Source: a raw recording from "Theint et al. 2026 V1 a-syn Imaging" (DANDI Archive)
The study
Lewy body dementias involve alpha-synuclein aggregates in cortical neurons and impaired visual perception. The authors injected primary visual cortex (V1) of Thy1-jRGECO1a mice with alpha-synuclein pre-formed fibrils, which seed aggregates, or a control solution, and imaged the awake mice through a cranial window over the following months, at rest and during drifting gratings.

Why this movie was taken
It is one of many recordings made to measure neuronal activity over time. Mouse 649, awake and head-fixed, faces a black screen 5 months after injection; the file does not say whether it received fibrils or control. No stimulus is given. The field is in upper layers of V1. jRGECO1a is a red calcium indicator that brightens in neurons and their processes when they fire; it does not report aggregates. Left: fluorescence. Right: rise above each pixel's 30th percentile (dF/F, black 0% to white +96%), smoothed, with dim pixels damped; faint flickering grain is photon noise. Pixels 1.1 µm, each panel about 0.4 mm wide. Imaged at 10 Hz, 4 raw frames averaged per movie frame (0.4 s); a 59.6 s excerpt, raw frames 2251-2850 of 3000. Frames are rigidly aligned; motion in depth and bleaching are uncorrected. The excerpt was not chosen for its content and may be uneventful.

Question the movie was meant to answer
Which cells or processes in this field change in brightness without visual stimulation, when, how often, and singly or together?

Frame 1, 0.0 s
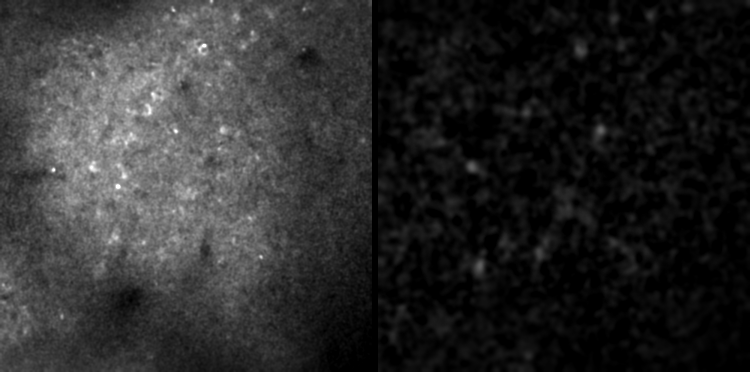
This is a patch of upper-layer visual cortex in an awake mouse, where excitatory neurons, the main cells in which Thy1 drives jRGECO1a, are embedded in a dense felt of dendrites and axons. When a neuron fires, voltage-gated channels admit calcium, the indicator brightens within a fraction of a second, and the signal fades as calcium is pumped out. The diffuse glow is mostly this neuropil. A few cell bodies stand out as small rings, as expected when the indicator fills the cytoplasm but not the nucleus. Compact steady puncta could be cut processes or indicator stored in lysosomes, which is known for red indicators; they cannot be read as alpha-synuclein aggregates. Dark gaps are probably blood vessels that absorb or shadow the light.

With only a black screen ahead, any firing should reflect ongoing cortical traffic and inputs tied to arousal or movement. The recording asks which cells join in, and whether alone or together.

At this moment the network is quiet. A handful of scattered spots, several about the size of a cell body, sit modestly above their own baselines, while most neuropil does not rise above the grain. One frame cannot show whether these signals are starting or decaying, or whether the cells are linked.

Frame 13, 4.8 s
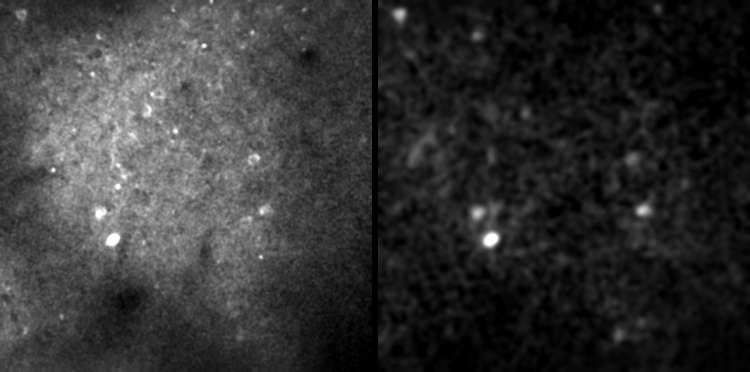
A few neurons now fire in a string of brief episodes, a sparse pattern common in upper-layer cortex. One cell body, inconspicuous at the start, is at the top of the dF/F scale at 0.8 s and falls back within about a second. It rises strongly again at 2.8 s, dips at 3.2 s, then climbs from 3.6 s to the top of the scale at 4.8 s. Calcium probably entered in at least three spike bursts and was largely cleared between them.

A second cell, about 0.17 mm away, rises with the first and last of these but stays out at 2.8 s. It outlasts the first cell early on, so their timing overlaps without matching. A close neighbour of the brightest cell joins only from 4.0 s, and by 4.8 s a few others are up, including a ring-shaped cell in a far corner, with a faint neuropil lift. Shared input or arousal could cause this, but so few episodes cannot establish a link.

Some rings seen at 0 s have vanished while others have appeared, so motion in depth may contribute to these joint changes.

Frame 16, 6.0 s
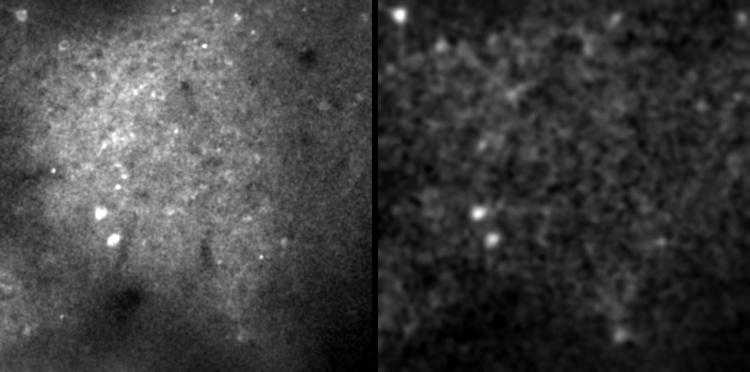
The later episode is passing from one set of neurons to another rather than ending everywhere at once. The brightest cell stays near the top of the scale through 5.6 s, then dims by 6.0 s, probably as its burst slows and calcium is cleared. The second cell fades over the same period, from about 60% to under 30% above baseline by 6.0 s. The bright cell's neighbour, only about 30 µm away, instead climbs to a peak near 5.6 s and stays high, and the ring-shaped cell in the far corner also strengthens. Neurons in the same episode therefore follow different time courses, which suggests staggered firing more than one synchronous volley.

By 6.0 s much of the neuropil has lifted modestly, by about 14% at the median, and a short branching process stands out. Summed activity in many dendrites and axons, perhaps tied to arousal or movement, could produce this. However, cell rings seen at 4.8 s have disappeared and another has appeared, so a shift in depth may explain part of the lift and some of the single-cell changes.

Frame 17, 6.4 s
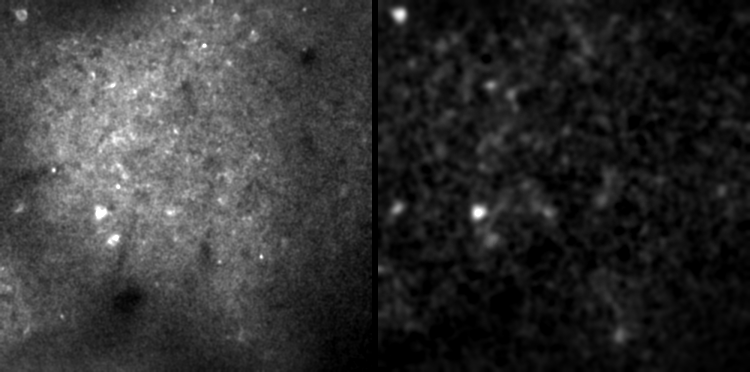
The late episode is narrowing to a few neurons. The brightest cell, already dimming at 6.0 s, keeps fading towards baseline at 6.4 s, consistent with calcium clearance after its burst. Its neighbour about 30 µm away stays at the top of the scale, as does the far-corner ring. Both are probably still firing, or fired recently enough that their calcium has not yet cleared. The adjacent pair thus overlapped but are now coming apart, which supports staggered firing.

The neuropil lift more than halves within 0.4 s, and only a stub of the branching process still stands out. Several cell rings change in the same step, some vanishing and others appearing, so a shift in depth probably contributes to that lift and its loss, and my earlier activity reading of it is weakened. A spot midway along the field's edge, faintly up through the episode, strengthens now, apparently with the neighbour, so it may be another active cell. The spot newly up among the upper rings is less certain and may be moving into focus rather than firing.

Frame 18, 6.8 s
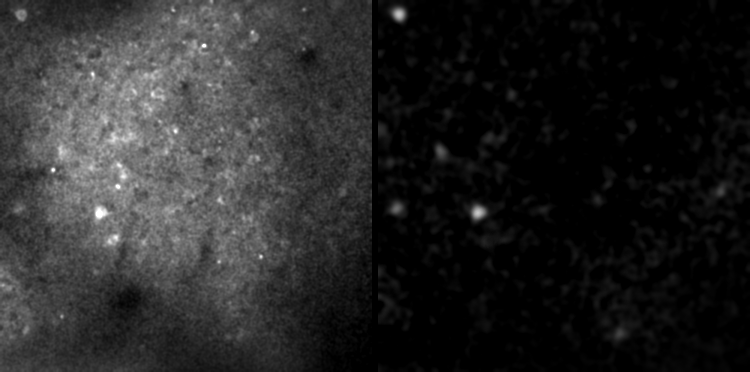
The late episode is now reduced mainly to two clearly active neurons, both starting to decline. The bright cell's neighbour and the far-corner ring each drop a step below the top of the scale but remain more than 60% above baseline, as expected if firing has slowed and calcium is being cleared. The spot midway along the edge stays modestly up with them. The formerly brightest cell has nearly reached baseline while its neighbour, 30 µm away, has not. The pair therefore end their responses at different times, which again argues against one shared volley.

The last of the neuropil lift is now gone, along with the remaining stub of process. Several small cell profiles vanish in the same step, including the spot among the upper rings, while an upper ring lost from focus during the lift returns. A shift in depth therefore probably contributes to this broad loss. It may also deepen the two neurons' decline, although jRGECO1a in Thy1 mice can lose half its signal in under 0.2 s (PMC6181368), so clearance could act this fast too. One modest new spot appears left of centre; a single frame cannot separate firing from refocusing.

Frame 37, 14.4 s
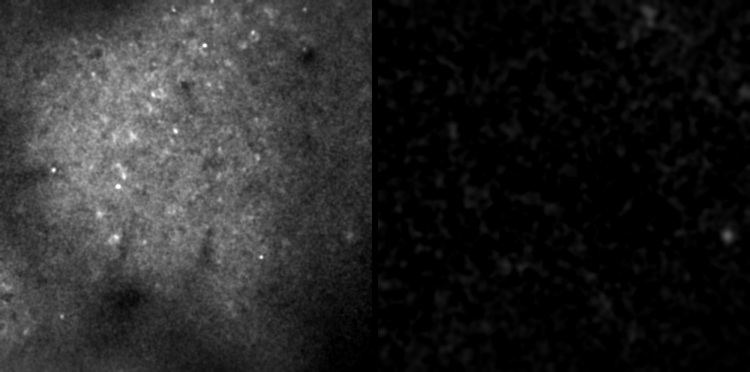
The late episode does not simply decay: the local pair fires again, and then once more before the network quiets. The bright cell's neighbour, still well up at 6.8 s, returns to the top of the scale at 7.6 s, and the formerly brightest cell rises with it to about half that. The brightest cell drops out by 8.4 s, while the neighbour fades over about 1.5 s, probably longer than clearance alone and so sustained by some further spiking. The far-corner ring declines smoothly over the same seconds.

Other neurons fire in between. A cell right of centre peaks sharply near 7.2 s and is fading at 8.0 s, alongside a diffuse lift in a lower corner. At 9.2 s a cell left of centre and an upper ring brighten with patchy nearby neuropil, and all have faded by 10.4 s.

At 11.2 s the pair fires together again, the neighbour leading at about 70% above baseline and the brightest cell at about 50%. Both are quiet by 12.4 s, consistent with a joint burst. A weaker joint rise follows at 13.2 s. By 14.4 s the field is nearly silent apart from one modest cell near the edge, with no sign of network-wide synchrony.

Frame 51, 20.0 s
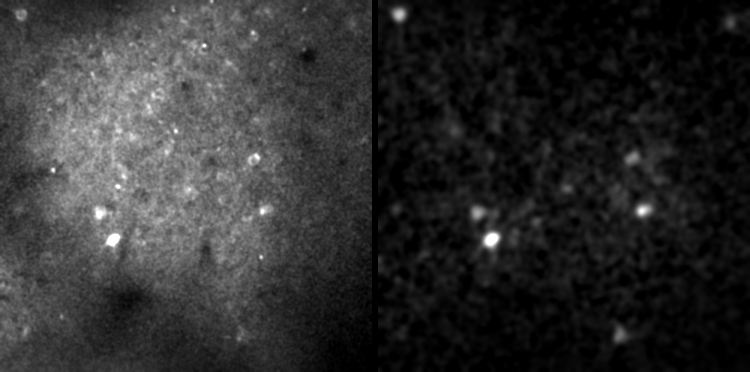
The network moves from scattered single-cell firing back into a shared episode, involving the same neurons as at the start. The earlier brightest cell and its neighbour 30 µm away both rise to more than half the scale by 15.2 s and are down by 16.4 s. The neighbour then rises again strongly at 16.8 s with its partner only faintly up, and fades by 17.6 s.

At 19.2 s the brightest cell is strongly up while its neighbour stays near baseline. By 19.6 s a ring-shaped cell about 60 µm from the distant partner flashes to near the top of the scale and the neighbour begins to join. At 20.0 s the brightest cell reaches the top, the neighbour is moderately up, and the cell 0.17 mm away brightens abruptly as the ring cell already fades. This recurrence strengthens the case for shared drive, perhaps arousal or local excitation, but the staggered onsets still argue against one synchronous volley.

The brightest cell's large leading rise is most likely firing. The far-corner ring and faint neuropil lift also return at 15.2 and 20.0 s. Either activity or a repeated depth shift could do this, though the ring's smooth decline after 6 s looked more like calcium clearance than focus.

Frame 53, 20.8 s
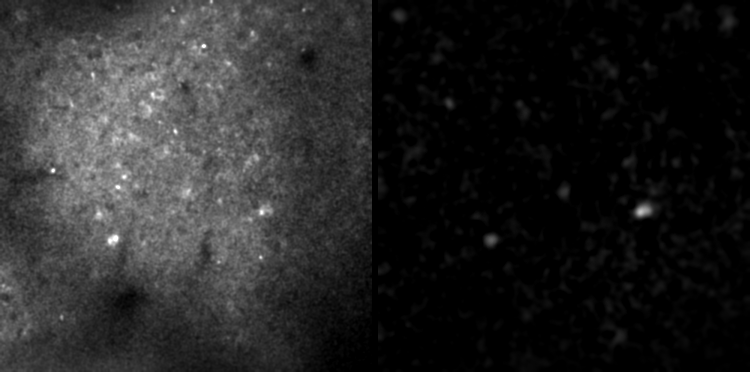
The shared episode is breaking up as its neurons stop firing at different times. The brightest cell drops from the top of the scale at 20.0 s to about 30% above baseline by 20.8 s, in steps over 0.8 s, as expected if spiking stopped and calcium is being cleared. Its neighbour 30 µm away, moderately active, fades almost to baseline. The cell 0.17 mm away loses only about a quarter of its signal and is now the strongest in the field, so it probably kept spiking. It also outlasted the brightest cell in the first episode but faded before it near 6 s, so these cells may share input without having a fixed order of shutdown.

The faint neuropil lift and the far-corner ring mostly fade over the same interval, as does the ring-shaped cell near the persistent one, which had peaked at 19.6 s and so fits clearance after a burst. Other rings emerge in the fluorescence, so a depth shift may account for part of the change and exaggerate the single-cell declines.

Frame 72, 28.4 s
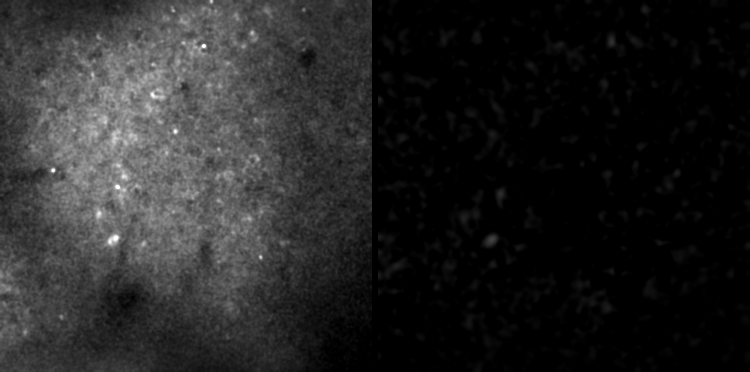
The network finishes the shared episode with one more burst, idles through scattered weak activity, then recruits part of the same group again. The brightest cell fires again at 21.6 s, rising to about 70% above baseline with its neighbour modestly up, while the cell 0.17 mm away is still decaying. A smaller joint rise of the pair follows at 22.8 s. A central cell then brightens alone but for weaker spots nearby at 23.2 s, followed by a faint patch right of centre at 24.8 s.

At 27.2 s the brightest cell is strongly up again and stays high through 28.0 s, with its 30 µm neighbour and another cell about 50 µm away rising modestly. The cell 0.17 mm away joins only weakly, near 27.6 s, which suggests varying subsets rather than a fixed ensemble. By 28.4 s only a modest signal remains in the brightest cell, so this was a burst of about a second.

That cell's body had nearly vanished from the fluorescence at 26.0 s, beside a diffuse lift, so refocusing may add to its rise. The similar gain in several separated cells still makes firing likely.

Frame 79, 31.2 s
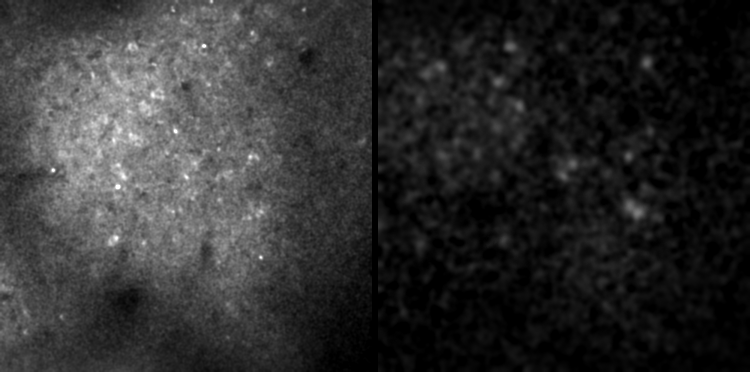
The network falls almost silent, then enters a weak, broad rise led by neuropil rather than by the familiar pair. The earlier brightest cell's last signal is gone by 28.8 s, confirming a short burst, and almost nothing rises above baseline through 29.2 s. A few isolated cell-sized spots come up modestly at 29.6 s, and the pair itself makes a small joint rise that peaks near 30.0 s and is over by 30.4 s.

At 30.8 s the neuropil lifts diffusely, mostly in the upper-left region and around the centre. By 31.2 s several cell-sized spots stand out in and beyond it, strongest in two clusters. One is central; the other overlaps the cell 0.17 mm away, so that distant partner may be modestly active without the pair, which stays near baseline. This again suggests changing subsets over one fixed ensemble.

Growth over two frames and sparing of the lower-left region fit regional synaptic and axonal activity, perhaps arousal-related. However, several upper and right-hand cell profiles sharpen in the fluorescence simultaneously, so a depth shift may contribute, and these modest somatic rises are not secure spikes.

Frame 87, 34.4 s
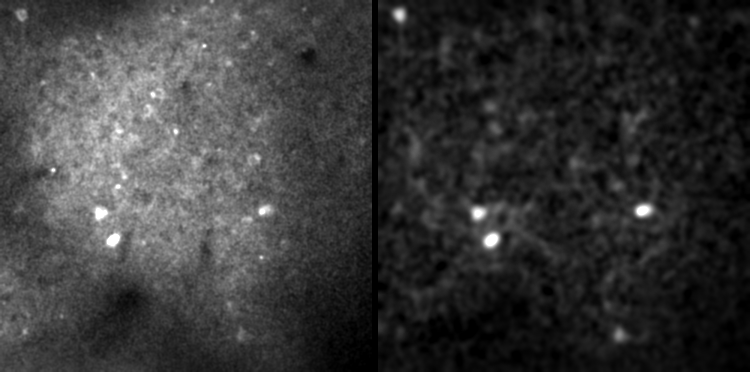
The network builds through a burst of the local pair into its strongest shared episode so far, again involving the familiar trio. The upper-left neuropil lift fades from 31.6 s. At 32.0 s the brightest cell jumps from baseline to the top of the scale, with its 30 µm neighbour and the cell about 50 µm away moderately up. It halves by 32.4 s, as expected of a short burst, while the neighbour rises again and leads through 33.2 s. At 34.0 s the order reverses: the brightest cell and the one 0.17 mm away are strongly up, with the neighbour only modest. By 34.4 s all three are at the top of the scale, probably from repeated bursts under common drive.

Neuropil has lifted broadly, and faint processes, perhaps dendrites, show near the pair. The far-corner ring has also returned, as near 6, 15 and 20 s, hinting that movement or arousal both excites these cells and shifts the tissue. A displacement is clear at 34.0 s, when several steady puncta dim or blur for one frame. A lower cell that had been rising also drops sharply by 34.4 s as another about 30 µm away strengthens. Fast clearance after a burst could explain that drop, but refocusing may contribute, perhaps to the neighbour's dip too.

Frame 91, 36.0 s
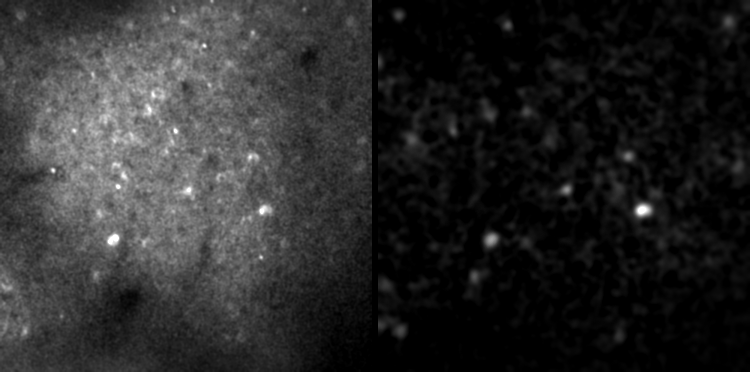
The shared episode passes its peak and breaks up cell by cell, each neuron stopping on its own schedule. The neighbour fades first, stepwise from 34.4 s to baseline by 36.0 s, slowly enough that its spiking probably tapered rather than stopped at once. Its partner 30 µm away stays at the top of the scale through 35.6 s and only then drops to a moderate signal, while the cell 0.17 mm away is still near the top at 36.0 s. Such plateaus probably need continued spiking. The distant cell outlasts the brightest here, as it did at 1 s, but it faded first near 6 s and barely joined at 27 s. Likewise the neighbour, last of the trio at 6 s, is first to go, so shutdown has no fixed order.

The far-corner ring dims gradually alongside them, more like calcium decay than an abrupt depth shift. In contrast, several upper-left cells and their neuropil lift at 34.8 s and mostly fade by 35.2 s, so refocusing probably contributes there. As the neuropil quiets and the faint processes disappear, a central cell rises.

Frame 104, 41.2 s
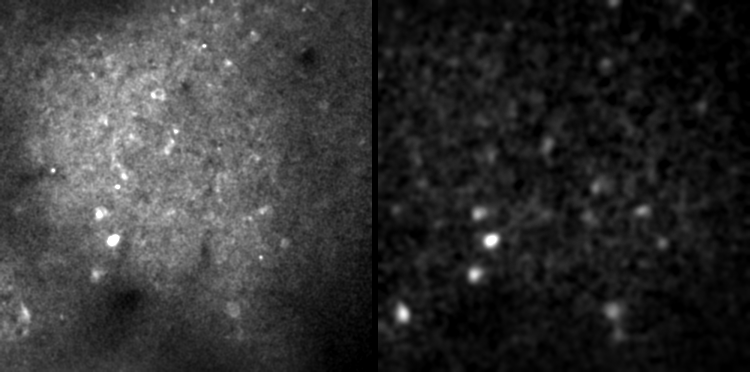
The network falls quieter cell by cell, then builds another shared episode around the familiar brightest cell. The cell 0.17 mm away outlasts it, still strong at 37.2 s, and sinks to about 30% above baseline by 38.4 s without fully clearing. Meanwhile a cell about 40 µm from the brightest, on the side opposite the neighbour, is moderately up from 36.4 to 37.2 s.

At 38.0 s a brief weak lift passes through the trio and neuropil, and a ring-shaped cell about 60 µm from the distant cell begins to brighten. It dominates at 38.4 s and peaks at 38.8 s, when an upper-left cell flashes with it for one frame. It halves by 39.2 s, then partly recovers at 39.6 s, when the brightest cell jumps to the top of the scale with its neighbour and the distant cell up too. The brightest cell stays there, with one slight dip, through 41.2 s, probably by continued spiking. The distant cell peaks at 40.0 s and declines, so it does not outlast the brightest so far.

Recruitment instead spreads locally at 41.2 s: the neighbour rises again, the cell 40 µm away on the opposite side strengthens, and an edge cell becomes bright. Neuropil remains broadly lifted from 39.6 s, consistent with shared drive or arousal, though sharpening upper rings at 40.4 s could partly reflect depth shifts.

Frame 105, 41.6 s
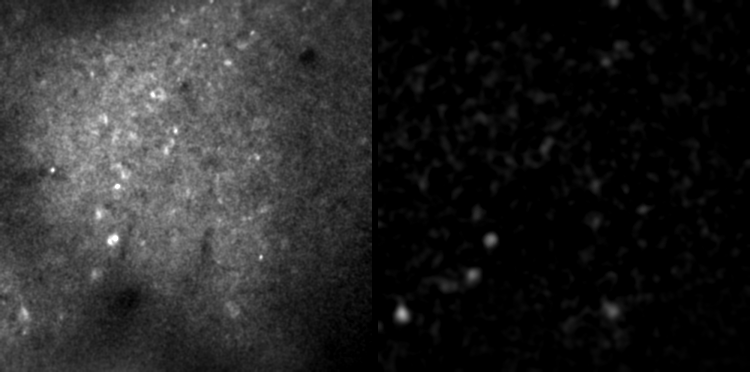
The shared episode collapses in a single step rather than cell by cell. The brightest cell falls from the top of the scale to a moderate signal, its 30 µm neighbour drops almost to baseline, and the cell 40 µm away on the opposite side weakens too. The cell 0.17 mm away is nearly gone, so this time it stops before the brightest. The edge cell also dims but is now the strongest, so it may still be firing or have fired most recently.

Spiking probably did stop or slow in several neurons together. The residual signal in the brightest cell fits incomplete calcium clearance, and falls of this size within 0.4 s are within reach of the indicator. The neuropil lift vanishes across the field in the same step, as it would if a common drive ended. However, a right-hand cell profile disappears, the lower disc blurs and one steady punctum dims, while a nearby upper ring stays sharp. A small depth shift may therefore exaggerate the synchrony of this ending, but it need not be the main cause.

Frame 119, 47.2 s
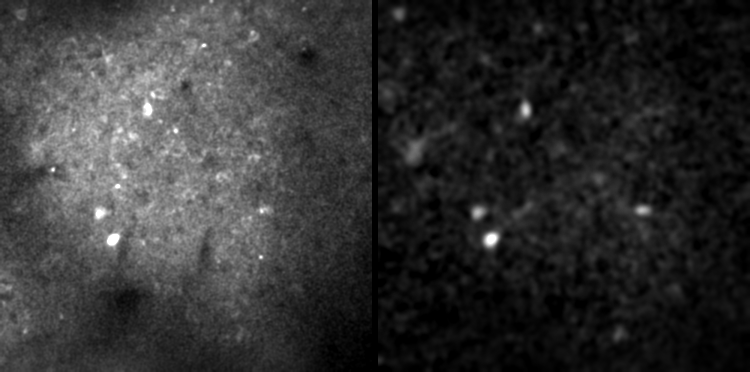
The network re-forms a shared episode within about 2 s, falls nearly silent, then starts another with a different mix of cells. At 42.4 s the ring-shaped cell that led at 38.4 s is strong while the brightest cell is almost back at baseline. By 43.6 s the ring cell peaks at the top of the scale, and the brightest cell and its 30 µm neighbour join strongly. At 44.4 s the ring cell is near baseline though its outline remains in focus, so calcium clearance probably explains much of its drop. The cell 40 µm from the brightest on its other side now leads.

The familiar cells are then silent from 45.2 to 46.4 s. An upper cell, modestly up since 43.6 s, brightens alone at 45.6 s and is fading by 46.4 s. By 47.2 s the brightest cell is back at the top of the scale, and the neighbour and the cell 0.17 mm away are up too, but not the ring cell. The upper cell brightens again, more strongly, while a ring about 20 µm from it stays in focus unchanged, so it probably fired. The far-corner ring and broad neuropil lift also return, consistent with arousal or movement, though a depth shift may contribute.

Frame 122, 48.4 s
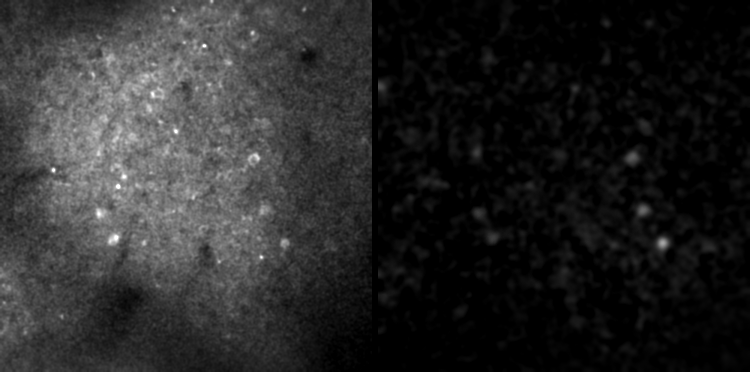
The shared episode breaks up, and what remains of its activity shifts from the familiar pair to cells on the far side of the field. The brightest cell holds near the top of the scale through 47.6 s, then falls to a modest signal by 48.0 s. Its 30 µm neighbour fades to near baseline, as expected if both stopped spiking and cleared calcium. The cell 0.17 mm away declines more slowly and outlasts the brightest, as near 1 and 36 s but unlike near 6 and 41 s.

By 48.0 s a cell about 40 µm from that distant cell has become the strongest, and the familiar ring-shaped cell rises modestly; both persist at 48.4 s. They may be firing in turn, but their outlines sharpen simultaneously in the fluorescence, so a depth shift probably contributes.

The upper cell loses most of its signal within 0.4 s at 47.6 s. A neighbouring ring remains in focus throughout, so this is better explained by rapid calcium clearance after a burst than by refocusing. The far-corner ring and broad neuropil lift also fade.

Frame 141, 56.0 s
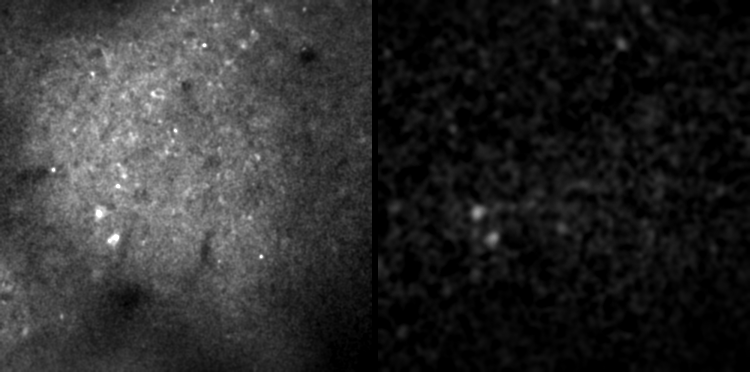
The network drops to near-silence, fires its familiar local pair, then passes activity among other single cells before returning to the pair. By 49.6 s the right-hand cells are near baseline, their outlines lost from focus, so refocusing probably shares in that ending. At 50.8 s the brightest cell and its 30 µm neighbour are strongly up, while the cell 0.17 mm away and the ring-shaped cell stay out, evidence for local co-recruitment without the distant partners. Both are at baseline by 52.0 s, consistent with a brief burst.

A cell among the upper rings flashes at 51.2 s as the pair falls, and again at 52.4 s, when the neighbour alone shows a faint rise. At 54.0 s a group of cells on the far upper side comes up together, and by 55.2 s the cell 40 µm from the brightest on its other side leads, with the pair silent throughout. The far-corner ring stays at baseline in these frames, so it remains tied to episodes that include the pair.

At 56.0 s the pair is moderately up again, the neighbour slightly ahead, with a faint broad neuropil lift. Common input remains likely, but the pair's bodies grow dim between episodes, so shared focus changes may exaggerate their coupling.

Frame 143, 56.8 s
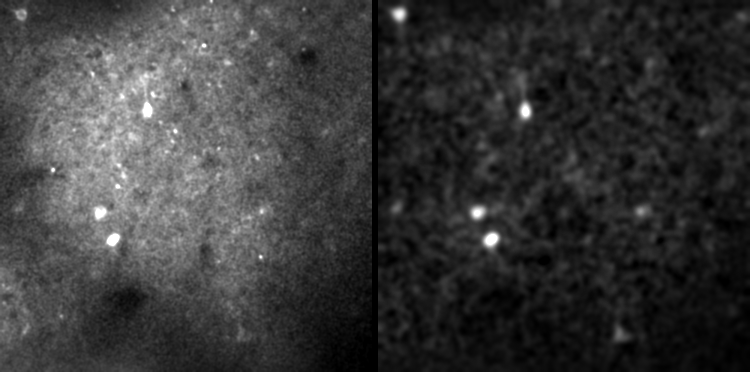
The familiar pair fires harder and a wider shared episode forms around it. Both cells were moderately up at 56.0 s. At 56.4 s the neighbour holds while the brightest cell dips slightly, then by 56.8 s both are strong and the brightest leads at the top of the scale, probably with fresh spiking. Their bodies were already visible, so refocusing alone is a less likely cause.

Other neurons join in this last 0.4 s: the far-corner ring strongly, and the cell 0.17 mm away and a lower cell modestly. The corner ring's return with the pair again fits common input or arousal.

The upper cell that brightened at 45.6 and 47.2 s also rises to full brightness. It now looks teardrop-shaped and trails a thin process, probably a dendrite carrying calcium as well. Its body was already dimly visible as a crescent at 56.4 s and the ring beside it remains in place, so a burst is the most likely cause. A spot near the process at 56.4 s disappears as the cell brightens, so a small depth shift may contribute.

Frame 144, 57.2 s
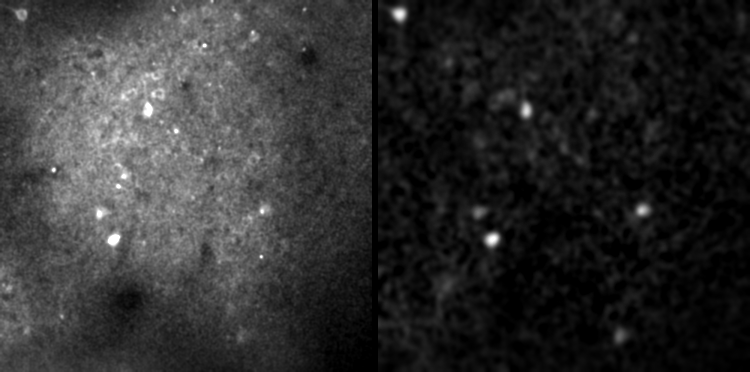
The shared episode changes its balance: the local pair separates while activity strengthens in a distant partner. The brightest cell only slightly relaxes and stays near the top of the scale, probably still spiking or only just stopped. Its 30 µm neighbour drops from strong to modest in one 0.4 s step, consistent with an ended burst and calcium clearance. The cell 0.17 mm away rises from modest to fairly strong, so it seems to be recruited late. The far-corner ring stays strong and the lower cell holds its modest signal.

Small movements in depth may add to this, since several rings sharpen beside the teardrop cell while its process fades, and the faint neuropil lift weakens. Steady puncta keep their brightness through the step, however, so any shift is probably slight and the neighbour's fall is mostly real. The teardrop cell's body dims by only about a quarter, which fits calcium declining slowly after a burst, probably with some continued spiking.

